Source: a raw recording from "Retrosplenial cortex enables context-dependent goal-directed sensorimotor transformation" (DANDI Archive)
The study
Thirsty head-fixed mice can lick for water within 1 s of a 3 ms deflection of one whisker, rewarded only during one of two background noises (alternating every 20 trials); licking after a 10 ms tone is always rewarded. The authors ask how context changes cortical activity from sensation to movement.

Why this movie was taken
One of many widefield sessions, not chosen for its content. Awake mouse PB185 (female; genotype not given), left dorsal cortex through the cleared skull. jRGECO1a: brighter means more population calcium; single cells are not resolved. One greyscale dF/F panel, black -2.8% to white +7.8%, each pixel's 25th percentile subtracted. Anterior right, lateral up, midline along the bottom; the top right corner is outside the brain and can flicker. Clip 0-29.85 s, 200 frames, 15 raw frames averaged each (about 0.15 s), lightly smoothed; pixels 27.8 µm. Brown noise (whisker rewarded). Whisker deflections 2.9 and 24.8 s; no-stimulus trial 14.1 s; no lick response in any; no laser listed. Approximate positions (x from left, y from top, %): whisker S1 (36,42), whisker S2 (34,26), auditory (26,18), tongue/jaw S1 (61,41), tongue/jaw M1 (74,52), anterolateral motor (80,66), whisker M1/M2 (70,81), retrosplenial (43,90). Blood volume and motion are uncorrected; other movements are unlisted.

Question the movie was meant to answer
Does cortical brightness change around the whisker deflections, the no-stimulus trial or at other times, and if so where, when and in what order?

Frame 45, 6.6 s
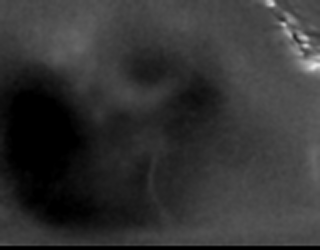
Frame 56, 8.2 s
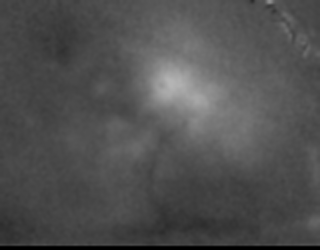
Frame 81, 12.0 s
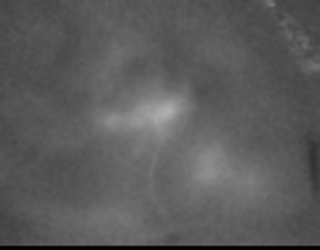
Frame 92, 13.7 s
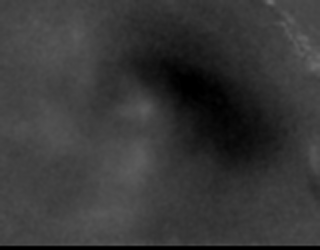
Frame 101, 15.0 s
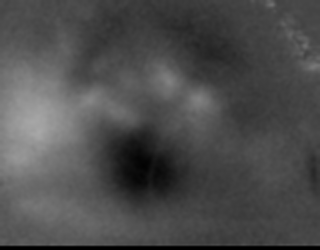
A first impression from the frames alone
Abrupt posterior silences of graded size, from one small round patch to nearly the whole visual territory. Seen: jRGECO1a drops below -2.8% across most of posterior cortex at 6.6, 17.0 and 27.3 s, and in a smaller wedge at 21.3 s. At 9.3 s the trough is a compact, rounded, shallower patch inside the same territory, which the notes missed. The 27.3 s drop takes one 0.15 s step and has largely recovered one step later. Similar anterior limits suggest an areal boundary. Established: neurons in awake cortex can fall silent together locally, and visual cortex changes with eye and arousal state. Inference: these may be local OFF states, or visual events such as a blink, saccade or change in light reaching the right eye. The 9.3 s patch could then be a part of the retinotopic map. Blood volume seems too slow for the fastest swings.

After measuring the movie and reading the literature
Visual cortex briefly dims in awake mice
In three awake mice the calcium glow at the back of the cortex, where vision is processed, repeatedly dipped for a fraction of a second, usually ending at a similar front border, most likely because many nerve cells there were briefly less active together; what sets off the dips is unknown.

What cannot be settled here comes first: eye video, spikes, a retinotopic map and the 100 Hz frames were not available, so the cause of these dips is untested.

The dips are real. At 27.3 s the posterior ROI falls 3.25% in one step and regains 2.26% in the next, while frontal cortex changes -0.42%, the off-brain corner -0.09% and vessels shift 0.6 px or less. The dark area ranges from 0.6 mm2 at 9.3 s to 13-14 mm2.

The description needs narrowing. 17.0 s never reaches the floor, the '21.3 s wedge' is the tail of a 13 mm2 event at 20.85 s, and most troughs are multi-frame clusters. Fall and rebound both above 1 SD in single steps occurs in only 11 frames, against 82 troughs, in five clips. Jaw S1 has more troughs than posterior cortex in this clip, 18 against 9, and posterior and jaw troughs coincide slightly above chance in two of five clips.

In units of each clip's SD, 59 of 80 posterior troughs in five jRGECO1a clips (three mice) end at the same anterior zone, against 0 of 6 in the tdTomato clip (one mouse); 64 small confined patch-frames were found, against 0. Fast posterior fluctuations are area-shaped in all five and diffuse in the control. Blood, lamp or motion alone are therefore unlikely, though the control has small posterior dips of its own and its deepest scaled reversal, -0.97, is not far from the weakest calcium clip, -1.20.

Processing: 15-frame averaging (5 in one clip) and an excerpt of one session cannot create an area-shaped fall, but they hide its true speed and alias anything above 3.3 Hz. Percentile subtraction shifts each pixel by a constant. Clipping at -2.8% makes edges look crisp and hides depth. Excerpting means rates may not represent the session.

The best-supported reading, inferred, is a brief fall of population activity in visual territory: internal low-frequency dynamics (50%) or an eye or light event (25%). The published 150 ms half-decay allows the fastest fall. Nearest work is widefield voltage imaging of spontaneous 5-Hz V1 bouts, whose evoked form is shared with retrosplenial cortex; our medial strip also follows (0.41-0.61), but spacing did not beat surrogates in any clip. Saccade-suppressed neurons are a minority.

The source-paper passages searched do not describe this. What is left as new is graded, border-respecting patches in calcium, with cause unknown. Aligning 100 Hz frames to the eye video would decide.

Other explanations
1. Saccade, blink or light change at the eye (25%). For: visual territory, small patches could be retinotopic. Against: somatosensory cortex shows the same kind of trough; only 12.0% of saccade-responsive neurons, themselves 9.4% of cells, are suppressed by all saccades. Untested, since the eye video was not available.
2. 3-5 Hz visual-cortex bouts specifically (about 20%, a subset of the 50% for internal dynamics). For: dips about 0.3 s apart in other2 and 0.2-0.4 s in other4; medial partner (0.41-0.61). Against: surrogates not beaten in 0 of 5 clips; Nyquist 3.3 Hz in four of five clips; isolated dips.
3. Part of wider, multi-area low-activity episodes (15%). For: 7.35 and 14.4 s, coincidence with jaw troughs p 0.05 in 2 of 5 clips. Against: p 0.18-0.70 in the other three.
4. Blood volume (6% as sole cause). For: the control has slow and some small fast changes. Against: none of 6 control troughs has the border. One control mouse only.
5. Lamp flicker or movement (4%). Against: frontal and corner barely change, vessel shift 0.6 px or less at the troughs tested.
6. Display: clipping and gain make lows look like black holes with crisp edges. It accounts for the look, not for the fall.

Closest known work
Nearest: PMC12894671 (opened, passages): widefield voltage imaging in awake head-fixed mice, spontaneous 5-Hz bouts in V1 (median 540 ms, about 0.025 per s); evoked cycles of V1-wide depolarisation then hyperpolarisation, shared with retrosplenial but not barrel or motor cortex. Same: visual territory, brief repeated swings, a medial partner. Differs: voltage with haemodynamic correction and a measured rhythm; here a rhythm is not shown, troughs also occur in somatosensory cortex, and small confined patches occur. Left as new: only those graded patches in calcium, cause untested.
PMC10015011 (opened, passages): local complex voltage waves in awake mouse cortex; no visual troughs in the passages read.
PMC12632314 (opened, passages): defines ON/OFF periods and induces them locally in awake mice; induced, electrophysiology.
PMC10506534 (opened, passages): saccade-enhanced and saccade-suppressed neurons in visual cortex; single cells.
PMC6181368 (opened, passages): Thy1-jRGECO1a half-decay 150 ms (GP8.20).
PMC5883328 (abstract opening only): arousal effects depend on sensory modality.
PMC5444194 (3-5 Hz V1 oscillations) and PMC8815448 (alpha oscillations) could not be opened; known only from the reference list of PMC12894671.

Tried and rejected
Rhythm as a proven feature: posterior p = 0.21, 0.25, 0.71, 0.10, 0.44 against 1,000 phase-randomised surrogates each. The test keeps the spectrum, so it does not exclude a rhythm.
Dips sharper than peaks: skew negative in 4 of 5 jRGECO1a clips, +0.22 in other6.
Posterior-only: rejected.
Independence from somatosensory troughs, which I had assumed: not supported as a general claim.
'Bright peaks share the border': narrowed. 20 of 58 peaks end at 80-105 px (20 have no border, 18 elsewhere), against 54 of 82 troughs (14 none, 14 elsewhere). The fast correlation maps still show the same area.
Raw-amplitude comparison with tdTomato was unfair to a dimmer-changing signal, so it was repeated in SD units.
Area values printed in a check carry a wrong scale and were replaced by a check. Control frames contain saturated patches and a black left margin.

